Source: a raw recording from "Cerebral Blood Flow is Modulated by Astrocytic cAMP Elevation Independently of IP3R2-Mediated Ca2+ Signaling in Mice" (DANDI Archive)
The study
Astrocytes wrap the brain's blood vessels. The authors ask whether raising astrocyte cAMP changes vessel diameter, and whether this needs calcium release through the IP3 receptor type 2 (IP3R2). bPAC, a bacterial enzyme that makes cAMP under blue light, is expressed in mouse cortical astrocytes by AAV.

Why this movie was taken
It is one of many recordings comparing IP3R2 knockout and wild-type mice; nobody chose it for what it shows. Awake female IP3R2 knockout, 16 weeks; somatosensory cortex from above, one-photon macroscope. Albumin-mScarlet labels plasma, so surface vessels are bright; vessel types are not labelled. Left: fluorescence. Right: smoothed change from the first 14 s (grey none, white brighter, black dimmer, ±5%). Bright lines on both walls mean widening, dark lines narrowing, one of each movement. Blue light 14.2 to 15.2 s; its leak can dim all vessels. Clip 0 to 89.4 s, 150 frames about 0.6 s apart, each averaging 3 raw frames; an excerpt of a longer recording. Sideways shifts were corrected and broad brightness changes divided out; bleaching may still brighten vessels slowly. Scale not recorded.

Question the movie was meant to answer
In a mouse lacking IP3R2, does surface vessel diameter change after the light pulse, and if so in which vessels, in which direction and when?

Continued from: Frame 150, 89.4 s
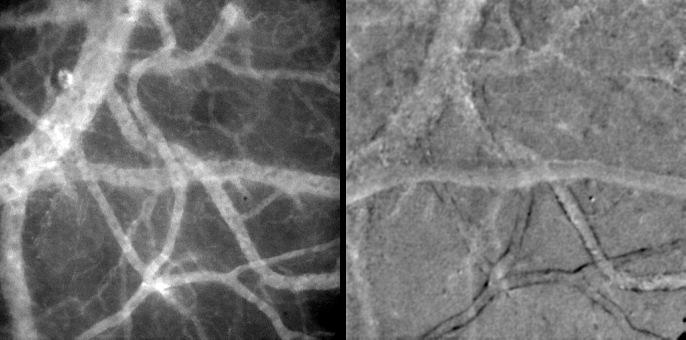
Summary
Smooth muscle sets the diameter of pial arteries, and veins collect the blood; artery and vein identities here rest on shape and behaviour. The presumed artery oscillated throughout, about every 7 to 8 s. Before light it widened by 11% near 2 s, narrowed by 10% at 4.2 s, widened by 4 to 7% between 8.4 and 11.4 s and narrowed again at 13.2 s. The light came at 14.2 s, when the artery was already relaxing. It was 17% wide at 16.2 s, the largest and one of the longest dilations of the clip, near baseline at 18.0 s, and 8 to 13% narrow from 19.2 to 20.4 s. Ordinary swings followed, with dilations near 26, 31, 39, 44, 51, 69, 76 and 85 s, and the clip ends constricted at 89.4 s. Upstream limb and branches dilated and constricted nearly together; the branches often recovered last. Vasomotion or arousal probably drives the ongoing swings, though arousal was not measured.

Some veins changed slowly. The trunk widened by about 2 to 3% from 18 s until the mid-40s and was back at baseline by about 50 s. The oblique vein narrowed steadily: 2% by 36 s, 5% by 51 s and about 10% at the end. The slender limb near the node lost about 6% by 45 s and then held. From 82.8 to 84.6 s the trunk and oblique vein narrowed briefly together, just before an arterial dilation. The transverse vein mainly changed brightness, as plasma-rich blood drained through tributaries in pulses.

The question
The movie answers partly. Presumed arteries widen after light, peaking at 16.2 s, about 2 s after onset, at 17% against a pre-light maximum of 11%, and then narrow (19.2 s). The upswing began before the light, so part of it is spontaneous. An early widening also appears in another recording of this mouse and in two other knockout mice, at about 17, 7 and 6%, each above that recording's pre-light maximum (6, 4 and 2%). Of two wild-type recordings, one widened by about 8% (pre-light maximum 5%) and one did not. A component locked to the light is therefore likely in knockouts, so IP3R2 is not needed for it. Its cause is open: cAMP, arousal, or light itself, which dilates arterioles in mice without light-sensitive proteins (PMC5290324). No sustained arterial change follows: the tree is near baseline at 42.6 s, wide at 75.6 s and narrow at 89.4 s, and later swings match those before light. After the light the trunk widens slightly for about half a minute, while the oblique vein and slender limb narrow slowly (75.6 and 89.4 s). With only 14 s of baseline, these trends cannot be tied to light. Light-only controls without bPAC, repeats and longer baselines are needed.

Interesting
1. The oblique vein narrows steadily through opposite arterial phases (75.6 and 89.4 s), with both edges moving inward and staying about as sharp. This could mean slow venous narrowing from falling pressure or active tone. Confidence is moderate to high for a thinner plasma column, low for the cause. Test with two-photon cross-sections and light-only controls.

2. The slender limb that approaches the node stays narrow while the artery dilates (75.6 s) and does not share its rhythm, and a fine vessel continues its line beyond the node. It is probably a vein passing beneath the node, not a second arterial feeder. Confidence is low to moderate. Test by mapping flow direction and by labelling smooth muscle.

3. The trunk and oblique vein narrow at 84.0 s, about 1 s before one of the larger arterial dilations, and the trunk is also narrow at 0.0 s, before the first. Locomotion causes a similar early loss of blood from large draining veins in other mice (PMC11931294), so these swings may be movement-linked. Confidence is low. Test with running and pupil records.

4. Plasma-rich pulses reach fine vessels and tributaries on average about 2 s after an arterial dilation peak (18.6 s), often as constriction sets in, but sometimes at other phases (74.4 s). Red-cell entry into local capillary territories may fluctuate. Confidence is moderate for streaming, low for its cause. Test by labelling red cells alongside plasma.

